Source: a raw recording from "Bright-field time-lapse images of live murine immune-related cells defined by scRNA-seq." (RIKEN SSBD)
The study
The depositors filmed single live mouse cells in bright field, then isolated each with an automated cell picker and profiled it by single-cell RNA sequencing, which gave its type. One set covers three cell lines (T cell, leukemia, hematopoietic progenitor); another covers primary blood CD4+ T, CD8+ T and B cells.

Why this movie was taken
It is one of many single-cell recordings pairing label-free images with a sequencing-defined type; it was not chosen for any event. This cell was assigned to the hematopoietic progenitor line; the three lines were apparently imaged as a mixture (inferred from the file name). No treatment or control is recorded; medium, temperature and substrate are unknown. Nikon Ti2-E, 20x objective, one focal plane, 30 frames 1 min apart (0 to 29 min). Grey level is optical contrast and depends on focus; there is no reporter. The single panel is a 32 x 32 µm crop, enlarged 4x to 0.08 µm per pixel, so fine detail is interpolated. The crop appears re-centred on the cell in each frame (inferred), so travel cannot be read. Contrast is fixed; no frames were dropped or averaged.

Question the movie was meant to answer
None is stated for this movie; what can be followed is whether, and how, the cell's outline, size and internal texture change over 29 min.

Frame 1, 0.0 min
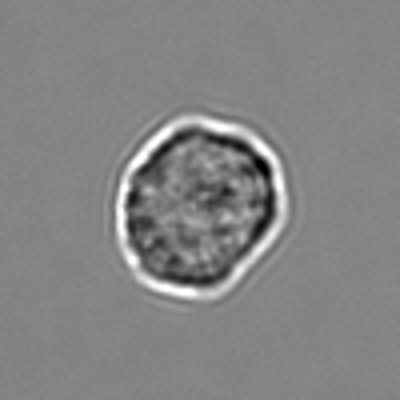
The system is one living mouse hematopoietic progenitor cell, identified afterwards by its transcriptome. Such progenitor lines typically grow as loosely attached or suspended cells, with a large nucleus in a thin rim of cytoplasm packed with mitochondria, vesicles and ribosomes for growth and division. The plasma membrane sits on an actin cortex: myosin tension rounds the cell, while local actin polymerisation or weakened membrane-cortex attachment pushes out ruffles or blebs. No stimulus is recorded, so the movie samples the cell's spontaneous behaviour: whether its cortex reshapes the outline, whether its volume holds, and how its contents rearrange over half an hour.

At the start the cell is intact, with a continuous, sharply refracting edge, and is slightly elongated at about 15 by 13 µm including the bright rim. Its cortex is not under uniform tension or is locally held, because the outline is faceted, with blunt corners and a flattened flank, rather than circular. No long protrusion, uropod or cleavage furrow is present, so it looks neither strongly polarised nor in cytokinesis. The granular interior probably reflects organelles and perhaps chromatin, but no nuclear boundary can be drawn without a label. A single frame cannot tell whether the corners are active protrusions or stable shape.

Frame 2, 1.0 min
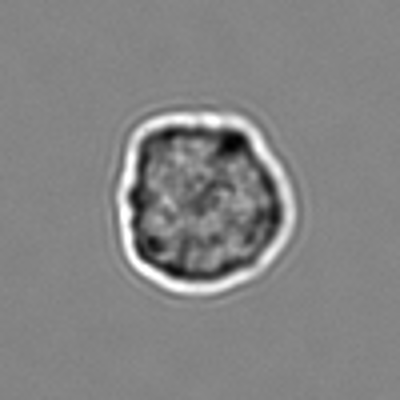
The progenitor both turns and reshapes its surface within one minute. The granule pattern matches the first frame best after a turn of about 30°, and the dense edge patch and its neighbouring corners have shifted round the rim in the same sense, so part of the change is probably the whole cell rotating and some corners are old ones carried round. Turning does not explain the rest: a flank that was straight now bulges outward, and the opposite side has become a broad, flat face between two shoulders. The corners of the first frame were therefore not all fixed shape. Probably local actin assembly pushes some stretches of cortex out while myosin tension pulls others in.

The cell now spans about 15 by 14 µm with an unbroken edge. Its projected area is only about 6% larger, so there is no sign of marked swelling or shrinkage. The edge patch is broader and darker, perhaps organelles gathered under a thicker shoulder, although a change of focus or tilt could do the same.

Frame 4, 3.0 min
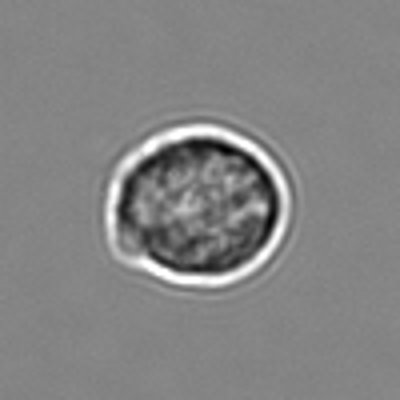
The progenitor is pulling most of its surface into a smooth oval and concentrating its protrusive activity on one side. By 2 min the flank opposite the broad, flat face has rounded, leaving a thin-rimmed bump at each end of that face. By 3 min one bump has flattened, and a pale, granule-poor bulge about 2–3 µm wide stands out at the other, with the dark body edge continuing behind it. This looks like a bleb: cortical tension probably raises internal pressure, and fluid cytoplasm pushes the membrane out where it is weakly held, leaving organelles behind. An actin-filled ruffle would also exclude organelles, and the bulge could be the first bump travelling around the edge; one-minute sampling cannot decide.

The cell now measures about 15 by 13 µm, so its shape has changed without obvious volume loss, and a single bulge is no evidence of death. The dense edge patch has dispersed into a thin peripheral band, so it was not a lasting structure.

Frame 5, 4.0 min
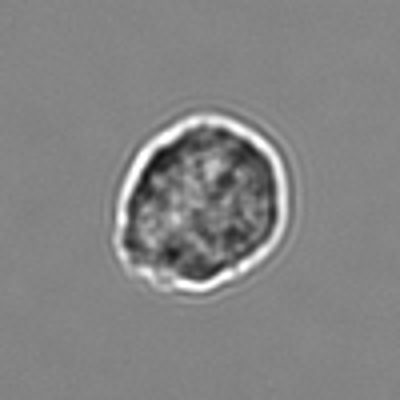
The progenitor shrinks its clear bulge within a minute while the same stretch of surface stays active. The outline and the granule pattern both match the previous minute best after a turn of about 25–35°, and that turn would carry the 3 min bulge to where a pale bump about 1–2 µm wide now stands. The bump is therefore probably the old bulge, partly drawn back and carried round, rather than a new one. Blebs in other cells rebuild an actin cortex and retract over about 1–2 min (PMC4632591), so this speed fits, but a ruffle folding back would also fit.

Beside the bump the cell has pushed out a blunt corner filled with darker, granular contents, and the membrane between them is uneven. If the cell did not turn, this corner would instead be the bulge refilled with cytoplasm and organelles, and the bump would be new.

The rest of the outline is faceted again, so the smooth oval at 3 min was a passing shape, not the start of lasting rounding. The cell measures about 15.5 by 13 µm, with no obvious volume change. The peripheral dark band is patchier, which could reflect moved organelles, tilt or focus.

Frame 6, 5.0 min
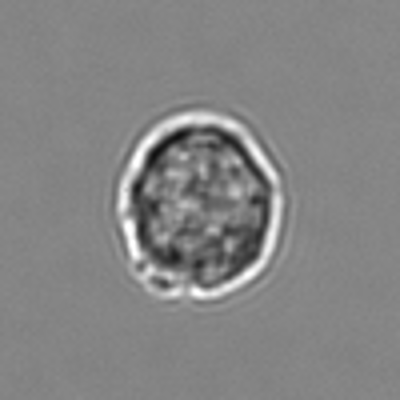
The progenitor keeps its protrusive activity on the same side, and the small bump seen at 4 min has probably grown into a larger pocket. It is now about 3 µm wide, with a thin outer edge and a bright line partly separating it from the granular body. A second bump about 1 µm across sits beside it. The neighbouring corner that held granules at 4 min has been pulled in, leaving a straighter flank, so protrusion and retraction are happening side by side.

This fits repeated blebbing where membrane is weakly held to the cortex, but folded ruffles would look similar. The dark centres may be cytoplasm or simply how small rounded pockets refract. Activity on one side since 2–3 min hints at a local cortical weakness or weak polarity.

Away from it, the cortex has rounded one end into a smooth dome while flattening an adjoining flank. The cell still measures about 15 by 13 µm, so no obvious volume change accompanies the reshaping.

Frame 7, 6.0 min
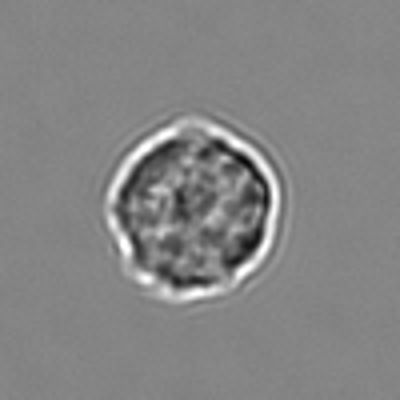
The progenitor has largely lost the pockets seen at 5 min and now pushes its surface out at a new place, on the far side of the cell. At the old site an uneven, thin-rimmed edge with a faint pale nub remains, and dark body contents reach the nearby margin. The cortex has probably drawn the pockets in or let cytoplasm refill them, which fits turnover within a minute or so.

Meanwhile the smooth dome opposite has become a blunt peak, with a pale, granule-poor cap about 2 µm wide and flattened flanks. This may be an early bleb or an actin-driven bulge, though tilt could also dim the edge there. Its position weakens the idea of one persistently weak side: cortical weak spots seem to arise at more than one site.

The body is slightly shorter and broader, about 15 by 13.5 µm, so the shape has redistributed without clear swelling or shrinkage.

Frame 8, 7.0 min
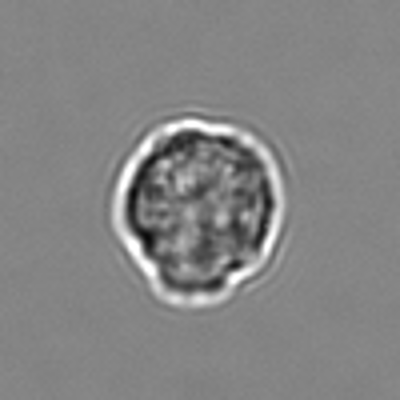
The progenitor has reversed its protrusion again: it flattens the new peak and pushes a broad lobe out on the side that carried the earlier pockets. The lobe is about 5–6 µm wide and stands out roughly 2 µm, with a notch at each shoulder. Unlike the pale pockets, it has a dark inner margin and is continuous with the granular body, so cytoplasm has probably flowed into it while stiffer or contracted cortex holds the neck. A large bleb or a blunt actin-driven lobe would both fit. It is too small and one-sided to suggest a cleavage furrow.

At the opposite end, dark contents now fill the pale cap and the edge is gently scalloped, so that bulge was also brief. The return to the old side partly restores the idea of a preferred protrusive region, unless the cell has turned.

The cell now measures about 15 by 13.5 µm, with an unbroken edge and no clear volume change.

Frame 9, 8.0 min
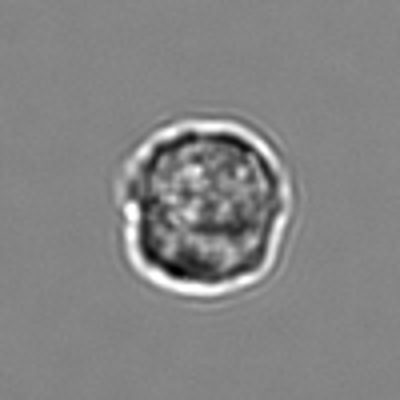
The progenitor has merged the lobe seen at 7 min into its body within a minute, so that end is now a broad, smooth curve without the two notches. The cortex may have pulled the lobe back, or its neck may have relaxed and let body cytoplasm flow in and widen it. The second reading gains some support from the shallow steps now on both flanks at mid-cell, which could be the neck displaced along the body, though new local bulges would look similar.

On one flank, just above its step, the membrane lifts into a pale pocket about 1–2 µm wide with the dark body edge continuing behind it, probably a small new bleb. The opposite flank has a gentler shoulder, so surface activity is again not confined to one side.

A dark band now crosses the interior toward the former lobe. It could be an organelle boundary, a nuclear edge or a surface fold; without a deep furrow, it is not evidence of division. The cell spans about 14 µm each way, with no clear volume change.

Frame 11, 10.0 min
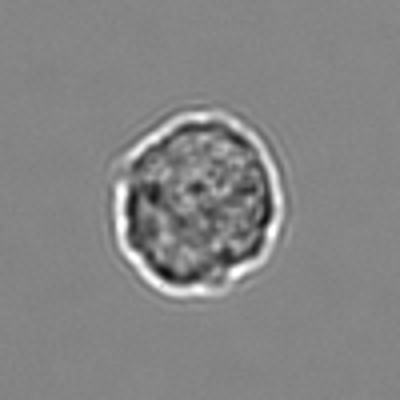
The progenitor clears one set of surface pockets and opens new ones over these two minutes, so its cortex keeps failing locally and recovering. By 9 min the pale pocket on the flank is gone and the edge there is smooth, while the end that carried the former lobe narrows into a blunt taper. By 10 min that taper has been reshaped: a pale pocket about 1.5–2 µm wide sits beside a sharp notch, with dark body contents behind it. This is probably a small bleb, although a membrane fold would look similar. A thin-edged corner also juts from the flank that held the earlier pocket, suggesting renewed weakness there unless the cell has turned.

The mid-cell steps have largely smoothed out. The dark internal band broke into patches by 9 min and is no longer recognisable at 10 min, so it was probably not a fixed division structure; organelle movement, rotation or focus could explain its loss. The cell measures about 15 by 13.5 µm, with no clear volume change.

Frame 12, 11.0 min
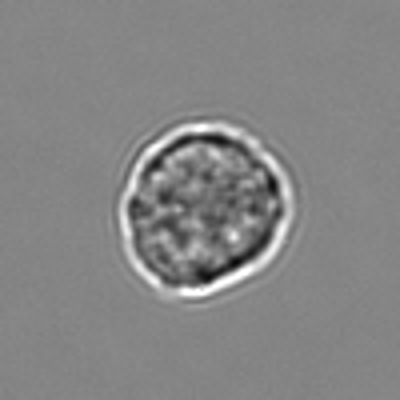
The progenitor has cleared both surface irregularities within a minute and drawn itself into a smoother body, so its cortex has probably regained a more even hold on the membrane. The pale pocket and its sharp notch are gone, replaced by a nearly straight flank about 6–7 µm long, and the thin-edged corner has become a smooth curve. This again fits bleb retraction, with myosin contracting a rebuilt actin cortex, although folds flattening out or the cell turning would look similar.

The cell is smoother but not rounder: its proportions are almost unchanged, and the straight flank and slight kinks elsewhere suggest that tension still varies around the edge. A continuous dark band now follows the straight flank, perhaps cytoplasm pressed against a taut cortex, but edge refraction could produce it too. The interior looks coarser, which could be organelle movement or focus.

The cell measures about 15 by 13 µm, with a projected area about 5% smaller than at 10 min and no clear volume change. Earlier smooth shapes lasted only a minute or so, so this is not yet evidence of lasting rounding or mitotic entry.

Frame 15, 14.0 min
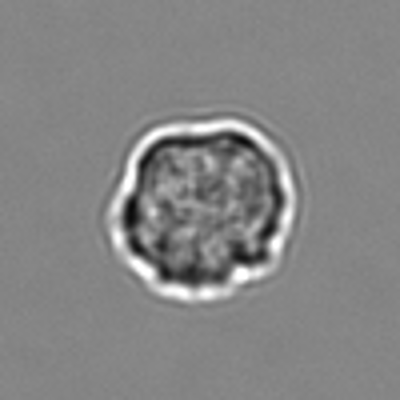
The progenitor keeps its even hold on the membrane only briefly, then deforms at several places at once and spreads. At 12 min it is a smooth egg about 15.5 by 12.5 µm, interrupted only by a pale nub at its narrow tip. By 13 min that tip is a broad curve, while a pale pocket has opened well away from it beside a stretch drawn inward, and another flank has flattened. By 14 min the pocket is gone. The outline is now lobed: one end is slightly dented between two shoulders, a side bulges, and the far end is scalloped, with a sharp notch beside a lobe 2–3 µm wide.

Dark contents reach into that lobe, so cytoplasm has probably entered it between patches of stiffer, contracting cortex; a folded ruffle would look similar. Simultaneous deformation suggests uneven tension around the whole cortex, not one weak side, and the lost smoothness argues against mitotic entry. The edge remains unbroken, but the outline has widened to about 15.5 by 14 µm, a rise in projected area of about 13% in the last minute and the largest so far. That is too fast for growth; the cell has probably flattened or tilted, although brief swelling cannot be excluded in one plane. Earlier pockets reversed, so this is not yet evidence of apoptotic blebbing.

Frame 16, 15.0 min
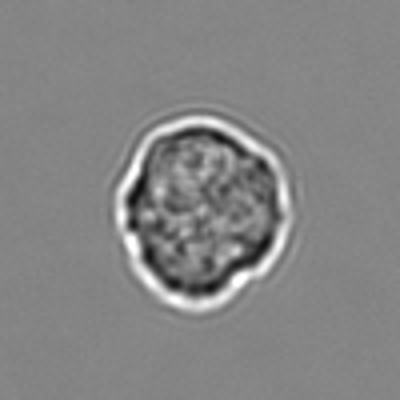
The progenitor stays spread while its lobed outline shifts, probably turning and reshaping together. The granules match the previous minute better after a turn of about 25° than without one. On that reading the convex cap now at one end is a shoulder carried round, and the shallow dip beside it is the earlier dent, not a new one. The alternative is that the dented stretch relaxed outward while its neighbour was drawn in. Turning alone does not explain the other end: the scalloped edge has filled into a smooth dome with a continuous dark margin, so cytoplasm has probably been pushed in as the cortex there relaxed. The cell measures about 15.5 by 14 µm with a slightly smaller projected area, so this looks like redistribution rather than swelling.

The small lobe has broadened into its flank, and a shallower indentation stands where the sharp notch was. Either the lobe's neck has widened or, if the cell has turned, this is a new dip beside the dome. Dips and bulges thus remain on several sides, and tension is still uneven.

No pale pocket is evident now, and the edge is unbroken. The paired indentations are too shallow and irregular to suggest a cleavage furrow.

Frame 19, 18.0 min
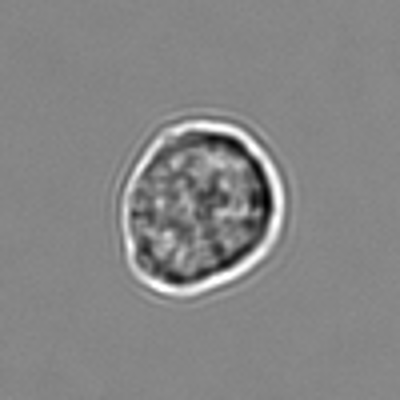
The progenitor runs one more cycle of local cortical failure and recovery while its outline steadily contracts. By 16 min the indentation left at 15 min has opened into a nearly straight flank, while the opposite side becomes ragged with bumps about 1 µm across. By 17 min that side carries a broad, granule-filled lobe about 6–7 µm wide, set off by a sharp notch. Small blebs may have merged or cytoplasm may have pushed through a weak stretch of cortex, although an actin-driven lobe would look similar. The notch is one-sided and gone by 18 min, so it was not a cleavage furrow.

The former lobe is now part of a smooth flank, probably because its neck relaxed or the cortex pulled it in. Only a small kink remains near the adjacent end.

The cell now measures about 14.5 by 12.5 µm. Its projected area has fallen a little each minute since 15 min and is about 15% smaller than then, with most of the loss in the last minute as the lobe is taken in. It may have gained depth or tilted, so volume loss cannot be concluded. The dark margin is stronger opposite the former lobe, which could reflect the same tilt or shifted contents.

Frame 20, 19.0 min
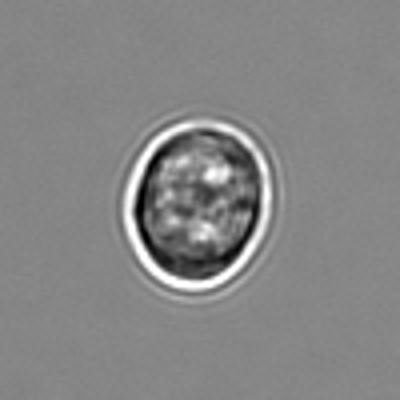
The progenitor carries further a compaction that has been building since its broad, lobed shape at 14 min, and its cortex now holds the membrane more evenly than at almost any earlier time. The kink near one end and the nearly straight flanks have given way to a smooth oval without pockets, lobes or notches. Myosin tension has probably spread more uniformly around a rebuilt actin cortex.

The outline is down to about 14 by 11.5 µm, the smallest projected area so far: about 11% below the previous minute and a quarter below 14 min. The rim is brighter and more uniform, though not thicker, than before; this would fit steeper sides, so the cell may have gained height as its outline narrowed, but focus or tilt could also do this. Real volume loss remains possible and cannot be tested in one plane.

The contents look coarser, with bright clumps toward the middle and darker, smoother zones at both ends. Organelles may have been drawn inward, or a different depth may be in focus. Earlier smooth shapes were brief, so neither mitotic entry nor apoptotic shrinkage is established.

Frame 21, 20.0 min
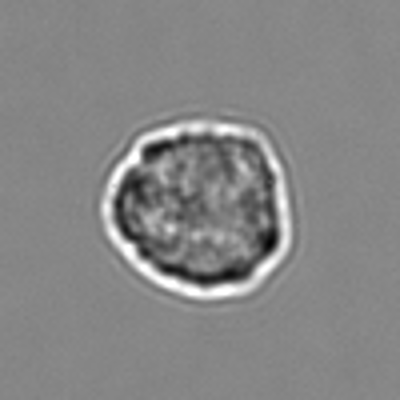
The progenitor abandons its compact oval within a minute, spreading to about 15 by 14 µm and becoming faceted again. The projected area has risen by roughly a third, too fast for growth. The cell has most likely sunk back from a taller or tilted shape, so the small outline at 18–19 min was probably not lasting volume loss. Rapid swelling would also enlarge it, but the cell is only back within its earlier size range.

The cortex is again under uneven tension. A broad, granule-filled lobe about 6–7 µm wide bulges from one end, set off by a clear notch on one flank and only a shallow step on the other. Cytoplasm has probably pushed through a relaxed stretch between tighter ones, though an actin-driven lobe would look similar. The opposite side is flattened between blunt corners.

The bright central clumps have given way to finer, more dispersed granules, through organelle movement or a changed focal depth. This reversal argues against both mitotic rounding and apoptotic shrinkage.

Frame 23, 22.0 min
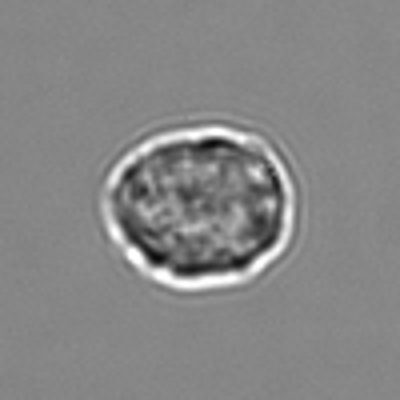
The progenitor dismantles the lobe from 20 min and evens out most of its outline, again in about a minute per step. By 21 min the notch has opened into a nearly straight flank and the lobe has narrowed to a blunt taper continuous with the body. The constriction at its neck has therefore probably relaxed as the cortex drew the lobe's sides in. Meanwhile, the flattened opposite side buckles outward at its middle, while an adjoining flank is pulled straight.

By 22 min those corners have merged into a smooth curve, leaving an oval about 15 by 13 µm. The slightly smaller outline lies within the cell's earlier range, so volume loss is not indicated. Recovery is incomplete: near one shoulder a pale strip about 1.5–2 µm long separates the dark body edge from the outer membrane, probably a small bleb or fold. A slight indentation also appears on the opposite flank. Tension thus remains locally uneven, and the repeated reversals favour ongoing cortical turnover over progressive blebbing towards death.

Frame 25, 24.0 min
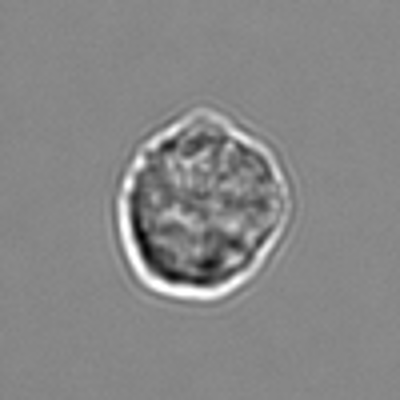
The progenitor first tightens its surface, then pushes out at a new site, elongating roughly at right angles to its previous long axis. By 23 min the pale strip near one shoulder has gone and that flank is smooth, consistent with a small bleb or fold being drawn in. The oval, about 15 by 12 µm and nearly 10% smaller in outline than a minute before, keeps only shallow dents on opposite sides, too slight and brief to suggest a cleavage furrow.

By 24 min one former long side has risen into a pointed, granule-poor cap about 2–3 µm wide, with dark contents behind it. Cytoplasm has probably pressed out weakly held membrane, though an actin-rich ruffle would also exclude organelles. A second thin-edged corner juts from an adjoining flank, while the cortex opposite the cap stays smooth with a dense margin. This could be brief polarity, but tilt would also thin one edge and thicken the other, and whole-cell turning may contribute to the axis change.

The cell now spans about 15.5 by 13 µm, within its earlier range, so sustained swelling is not indicated.

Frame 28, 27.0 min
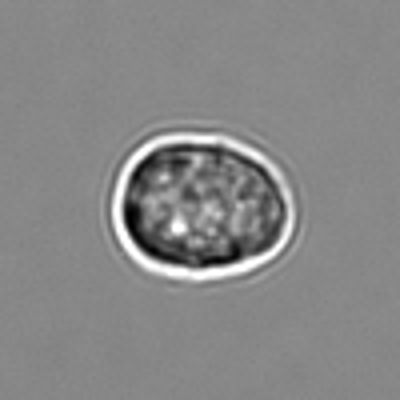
The progenitor takes in its latest protrusions and tightens into a smooth egg, resembling the compaction of 18–19 min. By 25 min the pointed cap has filled with granular contents and become a blunt end, while beside it the membrane stands off the dark body edge along 4–5 µm of flank, probably a shallow bleb or fold. By 26 min that gap has largely closed, leaving a thin-edged corner and a dent on one flank. Both are gone at 27 min, so the dent was not a cleavage furrow.

The long axis swings about 75–90° in one sense, more than half of it in the last minute. The outline at 27 min closely matches that at 26 min after a turn of about 45°, which favours whole-cell turning, but the granules do not match well enough to settle it and redistributed cortical tension could also re-aim the axis.

The outline narrows to about 14.5 by 12 µm, with projected area down about 13% since 25 min. Its rim is bright and even, consistent with more even tension and perhaps greater height. Because the earlier compaction reversed, lasting volume loss is not indicated. A bright spot about 1 µm wide inside could be a vesicle or droplet newly in focus.

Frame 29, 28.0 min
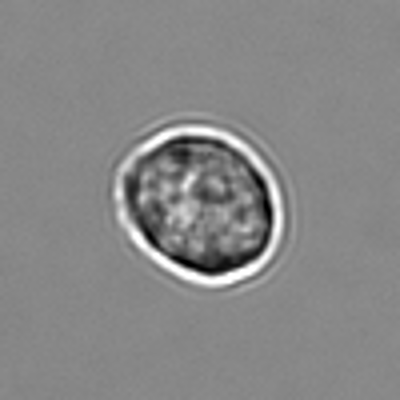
The progenitor stays compact but begins to deform again, so the smooth egg of 27 min is not held. One side is now rounded and dense-edged, while the opposite side draws into a blunt corner between two nearly straight flanks. At that corner the rim thins and dims over about 3–4 µm, with a dark band just inside. Membrane is probably bulging slightly where the cortex is weaker and its neighbours are taut, though tilt would also dim one edge; no clear bleb has separated.

The long axis swings a further 30° or so in the same sense as before, and the outline fits the previous one well after such a turn, so part of the change is probably continued turning rather than the narrow end broadening.

The outline is now about 14 by 12 µm, shorter and no broader, with a few per cent less area. Unlike at 20 min, the cell does not spread out within a minute, so the compaction is being held.

The bright internal spot is no longer recognisable where it was. A short bright streak nearer the centre may be the same body moved, or another structure in focus, so the spot gives no evidence of a stable inclusion.

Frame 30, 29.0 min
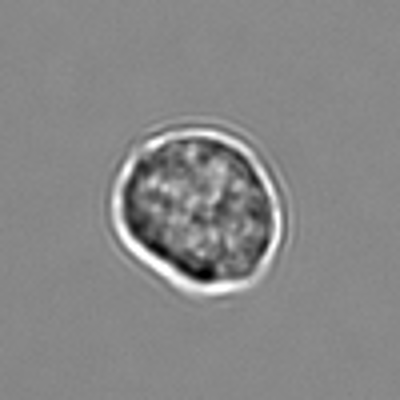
The progenitor smooths the blunt corner of 28 min and deforms elsewhere, ending the movie still reshaping. The former corner is now a curve with a thick rim, while a new corner juts from the side that had been rounded and dense-edged. Its rim is thin, and granular contents reach almost to the edge, so cytoplasm has probably pushed into a relaxed stretch of cortex; no pale bleb has separated. The flank between the two has straightened, with a dark band ending in a patch about 1.5 µm wide beside the new corner. This could be contents pressed against taut cortex, but tilt would also thin one edge and darken another.

The cell spans about 14.5 by 12.5 µm. Its outline is slightly larger than at 28 min but only back to the 27 min value and about 10% below the start, so the second compaction has not clearly relaxed when the movie ends. Over 29 min it stays intact, without division or sustained swelling. The small final outline could again be a taller or tilted cell, as the earlier compaction reversed, but real shrinkage at the end cannot be excluded. The reversals overall favour reversible cortical remodelling over progressive death.

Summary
The progenitor's outline reflects a balance: actomyosin tension probably rounds the cell, while internal pressure or local actin assembly pushes out weakly held membrane. No stimulus is recorded, so the changes appear spontaneous. Faceted at 0 min, the cell turned by about 30° and changed some of its corners and flats within a minute, then formed pale, granule-poor pockets at 3–6 min, mostly along one stretch of edge that probably turned with the cell, with a further cap on the far side at 6 min. A granule-filled lobe at 7 min merged into the body by 8 min, and small pockets came and went through 10 min. The cell was smoother at 11–12 min, spread and became lobed and notched at 14 min, and formed another broad lobe at 17 min. Its outline contracted each minute from 14 min to about 14 by 11.5 µm at 19 min, reopened to 15 by 14 µm at 20 min with a new lobe, became oval by 22–23 min, protruded again at 24 min and compacted at 27 min. At 29 min it was still compact and reshaping, with an unbroken edge. Cleavage and progressive blebbing were not seen.

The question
The movie stated no question; the followable one, whether and how outline, size and texture change, is partly answered. Outline change is clear: faceted at 0 min, capped at 6, lobed and notched at 14, lobed again at 20, cornered at 29, with most features reversing in one to two minutes. Size is partly answered: projected area ranged from about 125 µm² (19 min) to 169 µm² (14 and 20 min), and the first contraction reversed fully. The last three minutes stayed about 10–15% below the start, too short to call a trend, and one focal plane cannot measure volume. Texture is partly readable: the granule pattern can be matched between some neighbouring minutes, at times after a turn of 25–30°, but not over longer spans, and granule movement, tilt and focus cannot be separated. The molecular cause is not answered. Three other recordings of the same line also show changing outlines, but one keeps a granular lobe on one side for most of its 29 min, so the fleeting, shifting lobes here need not be typical.

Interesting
1. The cell makes pale pockets (3, 5, 6 min) and granule-filled lobes (7, 17, 20 min). They could be blebs at different stages or separate bleb-like and actin-driven protrusions. Moderately sure of the two appearances, unsure of mechanism. Test: image membrane and F-actin markers every few seconds, with myosin or Arp2/3 inhibition.

2. The outline shrinks gradually over 14–19 min, reopens by about a third in one minute, and shrinks again over 25–28 min without clear relaxation before the end. Cortical contractility may pulse, alternating height with spread. Low to moderate confidence: two episodes cannot establish a rhythm, and tilt could contribute. Test: longer recordings with 3D volume imaging and a myosin reporter.

3. The cell probably turns as it reshapes. Its contents match a turn of about 30° at 0–1 min and 25–35° at 3–4 min, and less securely about 25° at 14–15 min; its long axis swings about 75–90° at 24–27 min and a further 30° by 28 min. Moderate confidence for the first two steps, low for the later swing, where cortical tension travelling round the cell would also fit. Test: track surface beads or a nuclear label alongside cortical actin, without re-centring the crop.

